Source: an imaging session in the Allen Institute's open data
# A still picture in mouse visual cortex: held for up to two minutes, shifted in jumps, pulsed by licking

The mouse in this session was a beginner that could not stop licking. Each premature lick postponed the next change on its screen, so it ended up facing the same motionless stripes for as long as 130 seconds. Its impatience produced an unplanned experiment on what primary visual cortex (V1) does when the scene stays the same.

V1 kept reporting the picture. Each pattern of stripes held its own set of neurons active for as long as it stayed on. Under horizontal stripes that set stayed put. Under vertical stripes it crept from cell to cell and occasionally jumped, probably because the eyes moved. And about every three seconds, as the mouse lurched and tried the water spout, activity surged through the whole column of cortex.

## The circuit and the task

Visual signals travel from the retina through the thalamus to V1, arriving mainly in layer 4 and spreading to the layers above and below. Many V1 neurons prefer edges of one orientation. "Simple" cells also require the light and dark parts to fall in particular places, while "complex" cells tolerate a shift.

This 15-week-old male carried the calcium indicator jGCaMP8s, confined largely to cell bodies, in excitatory and inhibitory neurons alike. The two classes cannot be told apart here. The recording followed 2,507 neurons for an hour in a column 400 µm wide, at eight depths from 48 to 312 µm, 9.5 times a second. Activity is given as the percentage rise in fluorescence over baseline (ΔF/F).

At this early training stage, a static grating stays on the screen until it switches between vertical and horizontal. A lick within a second of the switch earns water. Each orientation has two versions, A and B, half a turn apart, which should swap the light and dark bars. This description rests on the listed angles, as the images were not available. There were 226 changes, 15 of them with free water.

For about 36 minutes the mouse worked. It answered 67 of 74 changes, typically in 0.4 s, whereas its licking rhythm alone would have caught about half. It also licked at 7 of 12 sham changes and spoiled 87% of trials by licking early. Then it quit, answered only 7 of the next 137 changes, and alternated between resting and running.

## What V1 holds

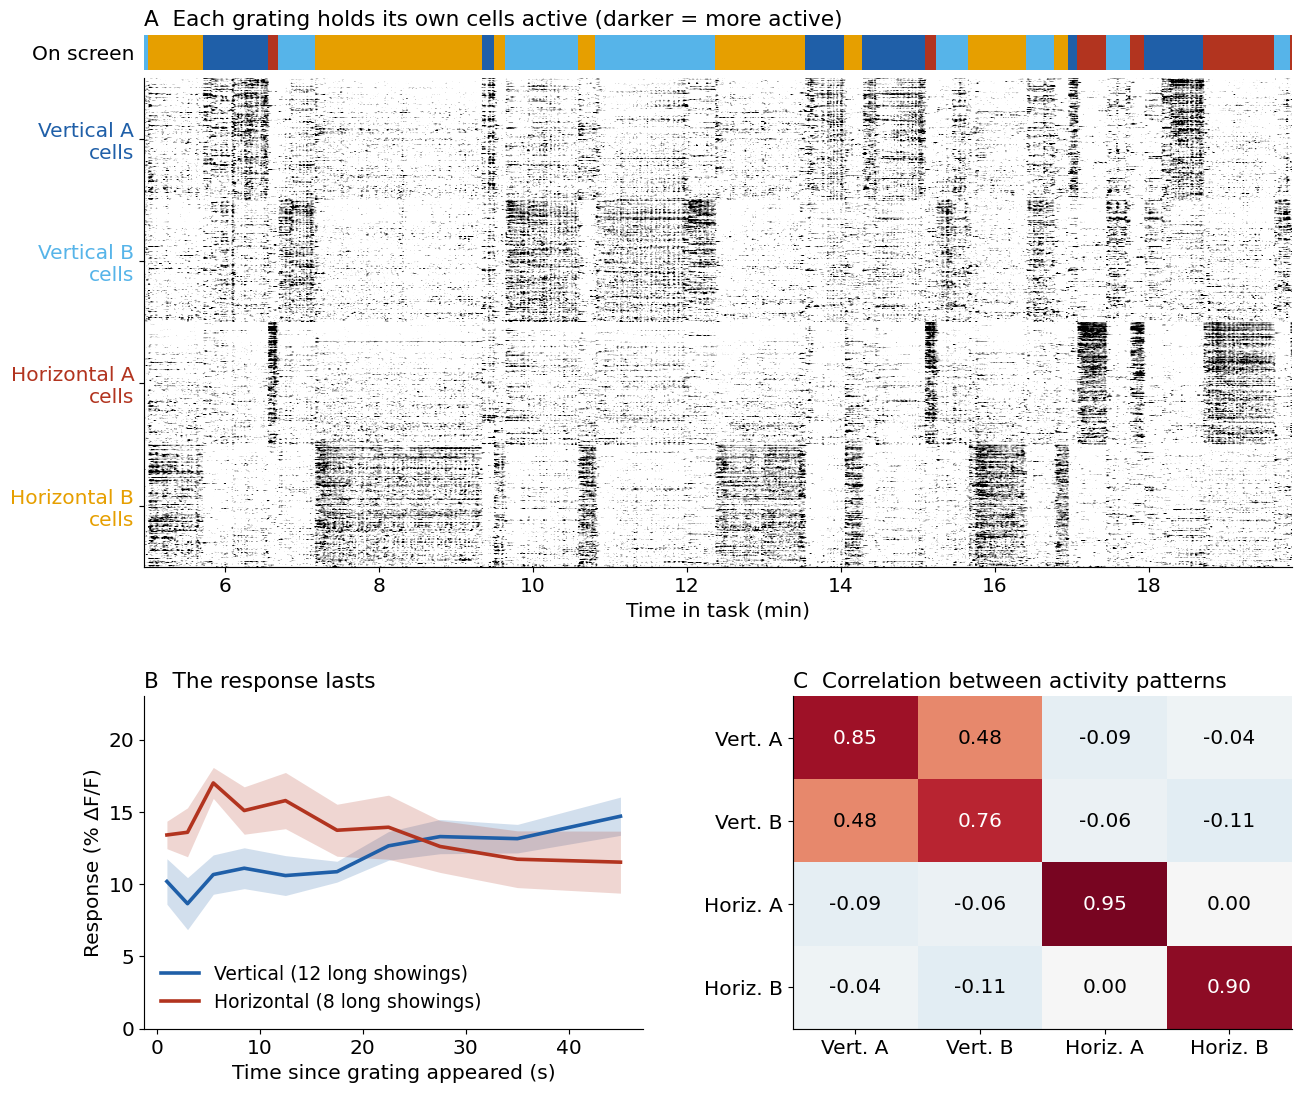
**1. The response to a motionless grating can last two minutes.** Between 2 and 7 s after a change, 64% of neurons distinguished among the four gratings, against 0.1% when the gratings' identities were shuffled. The share rose from about 40% at the two shallowest depths to 77% at 236 µm, and was about 65% below that. Other work finds that the share of cells responding to gratings also rises towards layer 4 (O'Herron and colleagues, 2020).

Cells identified in the last part of the session held their activity through the long waits of the first part (panel A). Across 20 showings longer than 35 s, their response averaged 12.2% at 2–7 s and 12.7% beyond 30 s. That flat average hides a difference (panel B). Horizontal responses sank to 75% of their early size, and to 40% by the end of the longest showing. Vertical responses tended to grow, to 136%. Both trends rest on few showings.

The population still gave the correct orientation in all 1,878 one-second samples of the working period, including 202 taken more than a minute after a change. Lingering calcium cannot explain this, because most of the signal was gone within a second once the grating was replaced. The likely source is continuing drive from the thalamus, perhaps refreshed by small eye movements and by the licking described below.

**2. The held pattern specifies where the bars are.** The task treats the two horizontal gratings alike, but V1 treated them as unrelated pictures. With each cell scaled to its own variability, their activity patterns had a correlation of 0.00, whereas repeats of the same grating gave 0.90–0.95 (panel C). Cells driven by one horizontal grating responded only 8% as strongly to the other, on trials not used to pick them. Only 16% of these cells gave even a half-sized response to the other version.

This is the behaviour of simple cells, whose light-preferring and dark-preferring zones must line up with the bars. It was nearly absolute at 236–273 µm, where the other version evoked 2% of the preferred response. At 124–199 µm and at 312 µm it evoked more than 10%, as expected if some cells there pool inputs with different preferred positions. The trend was not orderly, however: cells at 84 µm were as strict as those at 236 µm.

The two vertical gratings were less distinct, with a correlation of 0.48. The reason appears to be that the vertical pattern would not hold still.

## The vertical pattern slides

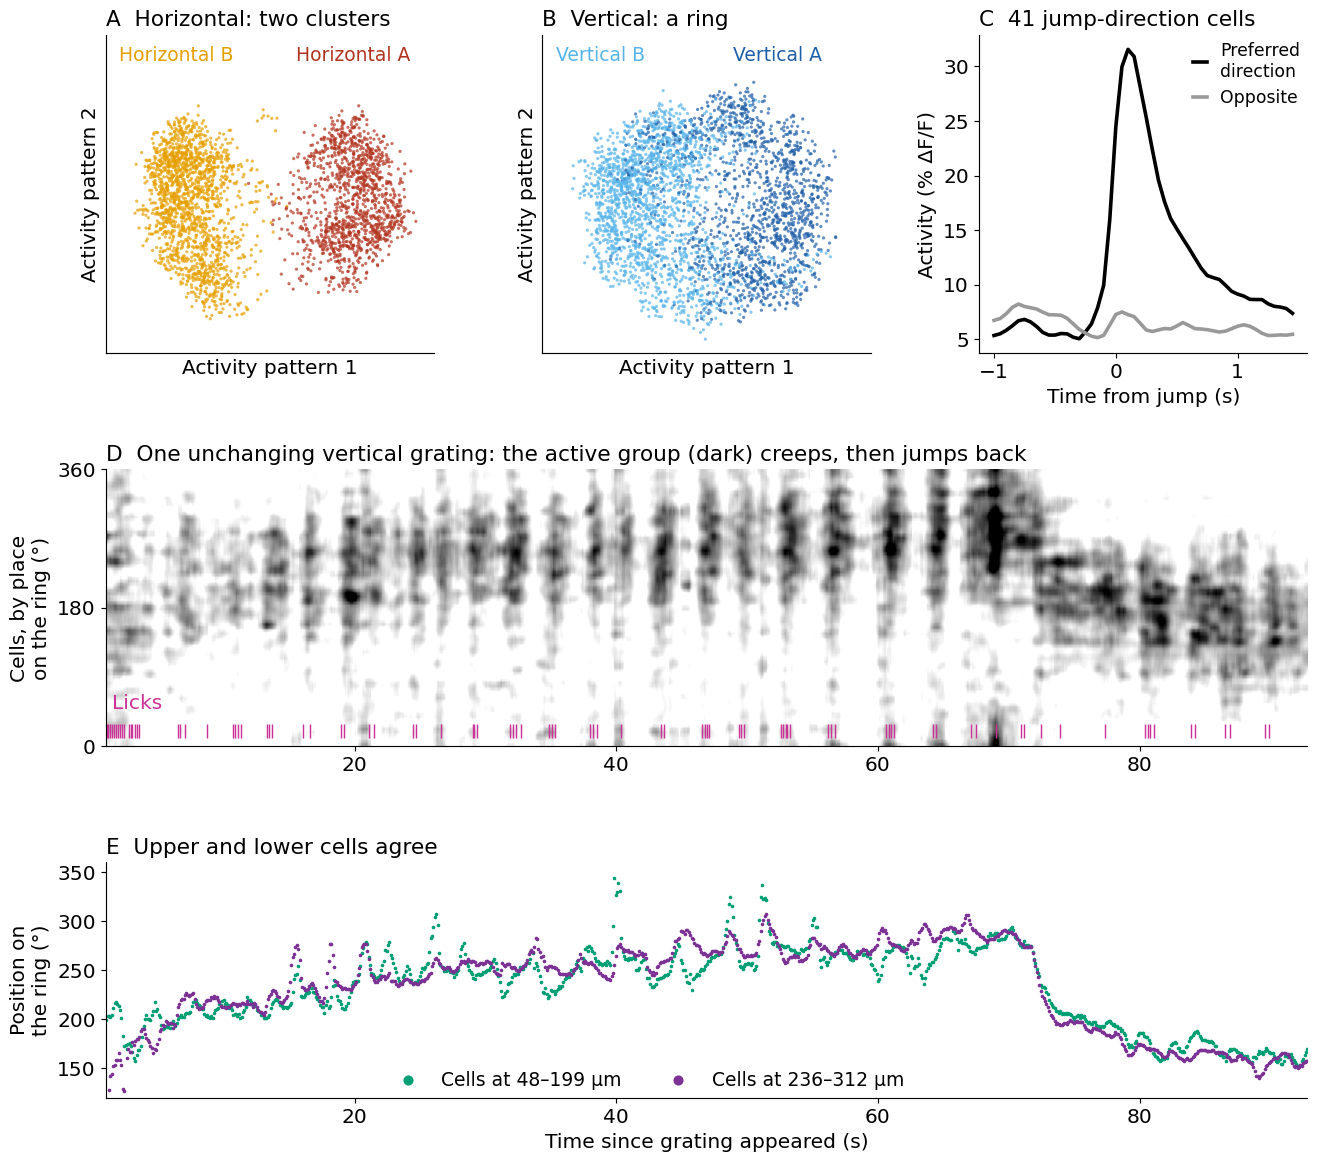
**3. Under an unchanging vertical grating, activity creeps and jumps around a ring of cells.** When each moment's activity is drawn as a point, horizontal-preferring cells form two clusters, one for each grating (panel A). The 439 vertical-preferring cells instead trace a loose ring (panel B). Each cell is most active at its own place on the ring, and all places are about equally represented. The ring is functional, since neighbours in the tissue had almost unrelated places on it.

The active group wandered far enough that, for 15% of the time, the cortex looked more as if the other vertical grating were on the screen. Under horizontal gratings this happened 0.7% of the time. The wandering was shared through the column. Separate sets of upper and lower cells typically agreed on the position to within 10° of the 360° ring, against 65° for mismatched moments of the same grating (panels D and E).

The creep ran at about 2° of the ring per second, in the same direction in 37 of 51 stretches. It was interrupted by 73 jumps, about three a minute. A typical jump covered a quarter of the ring and was mostly complete in 0.2 s, and 47 of the jumps ran against the usual creep. Jumps became more frequent after the mouse quit, rising from 2.2 to 5.1 a minute. Horizontal gratings produced only eight comparable events in 20 minutes, which argues against movement of the brain under the microscope.

Forty-one neurons, where chance would give two, distinguished the direction of a jump regardless of where it began or ended. They rose by about 24% for one direction and barely at all for the other (panel C). Thirty-five of them lay at 160–236 µm, and most did not belong to the ring. They also responded strongly to real changes, so they may simply be visual cells that prefer one direction of motion.

The probable cause of the jumps is eye movement. A sideways shift of gaze slides vertical bars across the retina, handing activity to simple cells that prefer a new bar position. Because stripes repeat, those positions form a ring. The same shift leaves horizontal bars unchanged. Head-fixed mice are known to make rapid eye movements, or saccades, almost only horizontally and about three times a minute, and V1 neurons signal their direction (Miura and Scanziani, 2022). Such saccades accompany attempts to turn the head (Meyer and colleagues, 2020). Here, when the mouse had quit and was not running, 48% of jumps coincided with a twitch of the wheel, against 15% of moments overall.

No eye record was available, so this remains an inference, and one prediction failed. A lasting offset of gaze should carry over from one vertical showing to the next, and across 77 pairs it did not. The eyes may simply have moved in between, but a shift generated within the brain is not excluded.

## How one picture replaces another

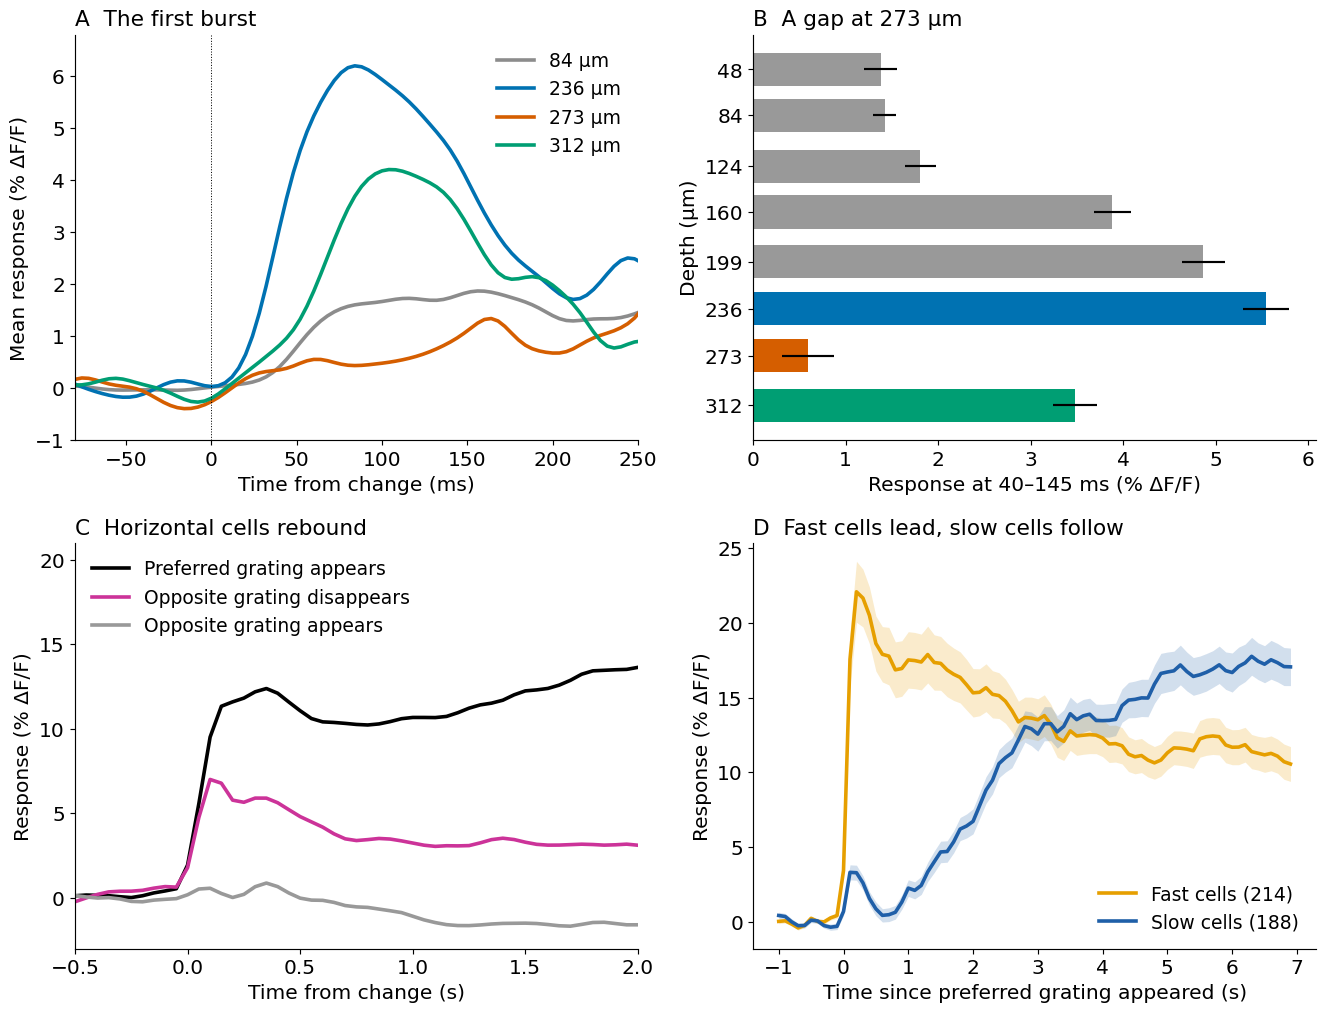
**4. A change arrives first at 160–236 µm and reaches the cells just beneath late.** The first burst reached half its height at about 40 ms at 236 µm. It did so at 48 ms at 160–199 µm, 56 ms at 84–124 µm and 64 ms at 312 µm (panel A shows four depths). These times are averages over many changes, each uncertain by roughly 10 ms, so 236 µm cannot be separated from 160–199 µm.

The size of the burst varied abruptly (panel B). It averaged 5.5% at 236 µm, just 0.6% at 273 µm, and 3.5% at 312 µm. The shares of cells reliably excited were 33%, 10% and 29%. The cells at 273 µm were late rather than blind. Their horizontal-preferring members took about 125 ms to reach half their initial response, against 50 ms at 236 µm, and eventually reached the same level (21% against 20%). Meanwhile, cells switching off with the old grating cancelled much of the early rise.

One guess is that 236 µm is layer 4, that 273 µm is a band at the top of layer 5 with little direct thalamic input, and that 312 µm contains layer 5 cells with thalamic input of their own. Cell bodies at 312 µm were indeed larger, 15 µm across against 13 µm. These depths are shallow for those layers, however, and no anatomy confirms the assignment.

**5. The first response reflects the difference between pictures, and the held pattern takes seconds to assemble.** A set of 618 neurons had a strong, lasting preference for one horizontal grating. They rose by 10.0% in the first quarter second after it appeared, and by only 0.4% when the opposite version appeared. Yet when the opposite version disappeared they rose by 6.5%, although the screen now showed vertical bars (panel C). This rise occurred at 106 of 113 such changes. About half was a rebound that faded within a second, and the rest was these cells' higher steady activity under vertical bars.

Removing a dark bar brightens a patch of retina much as adding a light bar does. The rebound is therefore what one would expect from cells whose inputs had adapted to the old picture, or that had been inhibited by it. For a moment, V1 carries something like a negative of the previous image.

The same neurons spanned a continuum of speeds (panel D). About 35% were fast, peaking at 0.2 s and then declining by half. At the other end, 30% gave only an initial blip and needed 2.2 s to reach half their final level. Speed was a stable trait of each cell, with a correlation of 0.76 between separate sets of trials. The slow rise appeared during work, rest and running. It was not a sluggish indicator, because the same cells lost half their signal within 0.3 s when their grating left.

The fast cells thus fade as the slow cells build. Inhibition recruited by the change and then slowly relaxing could produce the slow rise, though that is a guess. The slow cells reach their level far too late to guide a lick made at 0.4 s.

## What the mouse's own behaviour adds

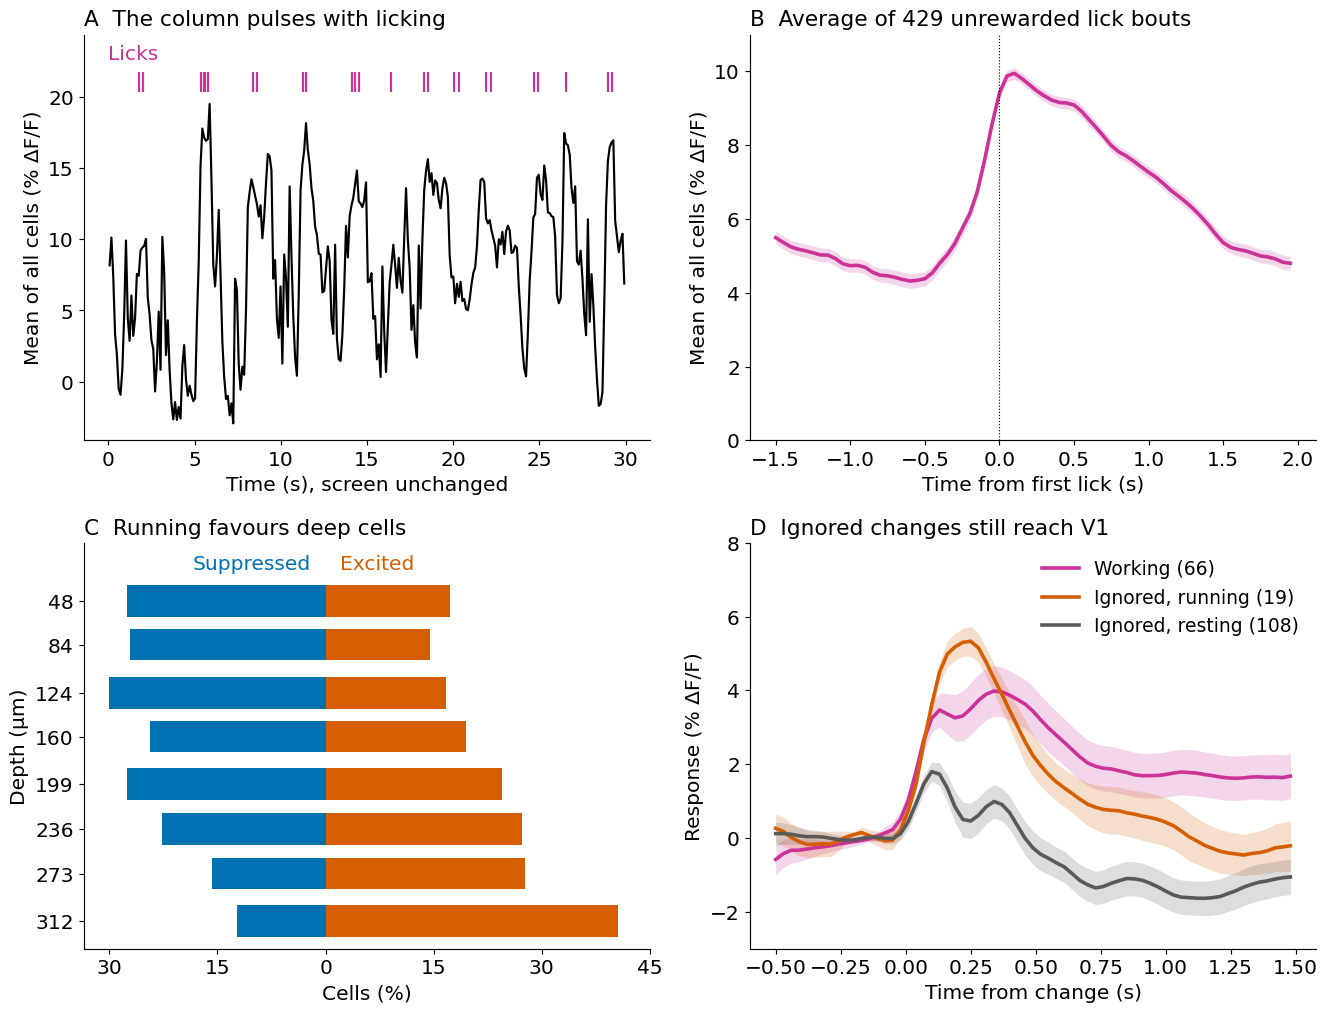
**6. A fruitless bout of licking raises mean activity about as much as a real change does.** While working, the mouse probed the spout in short bouts a median of 3.0 s apart. Across 429 unrewarded bouts with the screen unchanged, mean activity rose from 4.6% to 9.4% (panels A and B). That rise of 4.8 points compares with 3.7 points for the first burst after a real change. It excited 68% of neurons and suppressed 1%, where randomly shifted lick times affected 0.1%. The rise began about 0.3 s before the tongue touched the spout. It was largest at 273 µm, where cells were most active anyway. Sharp calcium transients became 1.5 to 2 times as frequent, so the pulse is unlikely to be tissue motion.

The pulse depended on the picture. It averaged 6.0 points under vertical gratings and 3.1 under horizontal ones. Vertical-preferring cells gained 8.3 points under vertical gratings and 2.4 under horizontal ones, which gives the stripes in the ring figure. Cells preferring horizontal A were likewise boosted most under their own grating, but those preferring horizontal B were not. A cell's response to licks did not predict its response to changes (correlation −0.05), so a downstream area could in principle tell them apart.

The tongue itself is probably not the cause. When the mouse was not running, about 95% of bouts came with a jerk of the wheel, and 22 bouts made while it was already running produced no pulse. After the mouse quit, 47 small wheel twitches without licks raised activity by 3.2 points. A general signal of movement or arousal, arriving through the thalamus or through neuromodulators, is the probable source. Small sideways eye movements could add to it under vertical stripes.

**7. Running changes which cells carry the picture.** With the grating held equal, running excited 24% of neurons and suppressed 23%, where chance would give about 1% in total. Individual cells behaved consistently between earlier and later runs (correlation 0.78). Part of this may be a shift of gaze. After the mouse quit, running displaced activity under both vertical gratings by about 110° around the ring, always in the same direction. Yet under horizontal gratings alone, running still excited 16% of neurons and suppressed 22%.

The balance shifted with depth (panel C). At 124 µm, 17% were excited and 30% suppressed. At 312 µm, 41% were excited and 12% suppressed. Only the deep imbalance was clear in sharp transients, so dimming by blood flow may exaggerate the shallow one. The seven neurons that followed running most closely all lay at 236–273 µm.

Running did not apply one common gain. Among the 618 horizontal-preferring cells, 22% more than doubled their activity under their preferred grating, while 26% lost more than half. Other work shows that running recruits several classes of inhibitory neuron during visual stimulation (Pakan and colleagues, 2016). Added excitation meeting unevenly distributed inhibition could split the population in this way.

The net boost was brief, and over whole runs sharp transients were about as frequent as at rest. Mean activity rose from 5.5% before a run to 9.4% in its first four seconds, and was back to 6.0% by its end. It then sank to 2.9% at 3–10 s after the mouse stopped. The rise and the later dip each appeared in 16 of 17 runs. Changes in blood flow could contribute to the dip.

**8. V1 went on registering changes that the mouse ignored.** The burst pattern seen during work identified 126 of the 130 changes that the mouse later ignored. It falsely flagged only 2 of 130 moments without a change, although most jumps around the ring also set it off.

The response was smaller when the mouse rested (panel D, where averaging across frames blunts the first burst). The first burst fell from 3.7% to about 2.5%, and the later part, at 0.2–0.45 s, fell from 3.8% to 0.7%. That might look like the loss of a signal for attention to the task. But during work, activity was already climbing towards the next lick, and equally long pauses without a change gave 1.0% early and 1.7% late. Moreover, 19 changes ignored during running evoked a full response, 4.0% early and 4.6% late. At 273 µm, the late response to ignored changes went from −0.6% at rest to 7.1% during running.

A large V1 response therefore accompanied an active body, whether or not the mouse answered. The mouse had collected about 0.7 ml of water when it quit. The likeliest explanation is that it lost motivation, and that circuits beyond V1 stopped acting on a signal that was still there.

## How far this goes

These results come from one column in one mouse on one day, so they cannot show what training changed. Work came first and rest came later, which entangles motivation with elapsed time, and arousal was not measured directly. The lasting, grating-specific patterns, the delay at 273 µm and the lick pulses are measurements. The eye movements and the layer names are interpretations. If the first of these is right, much of what looks like unreliable firing under vertical stripes is an accurate report of an image that has moved on the retina.

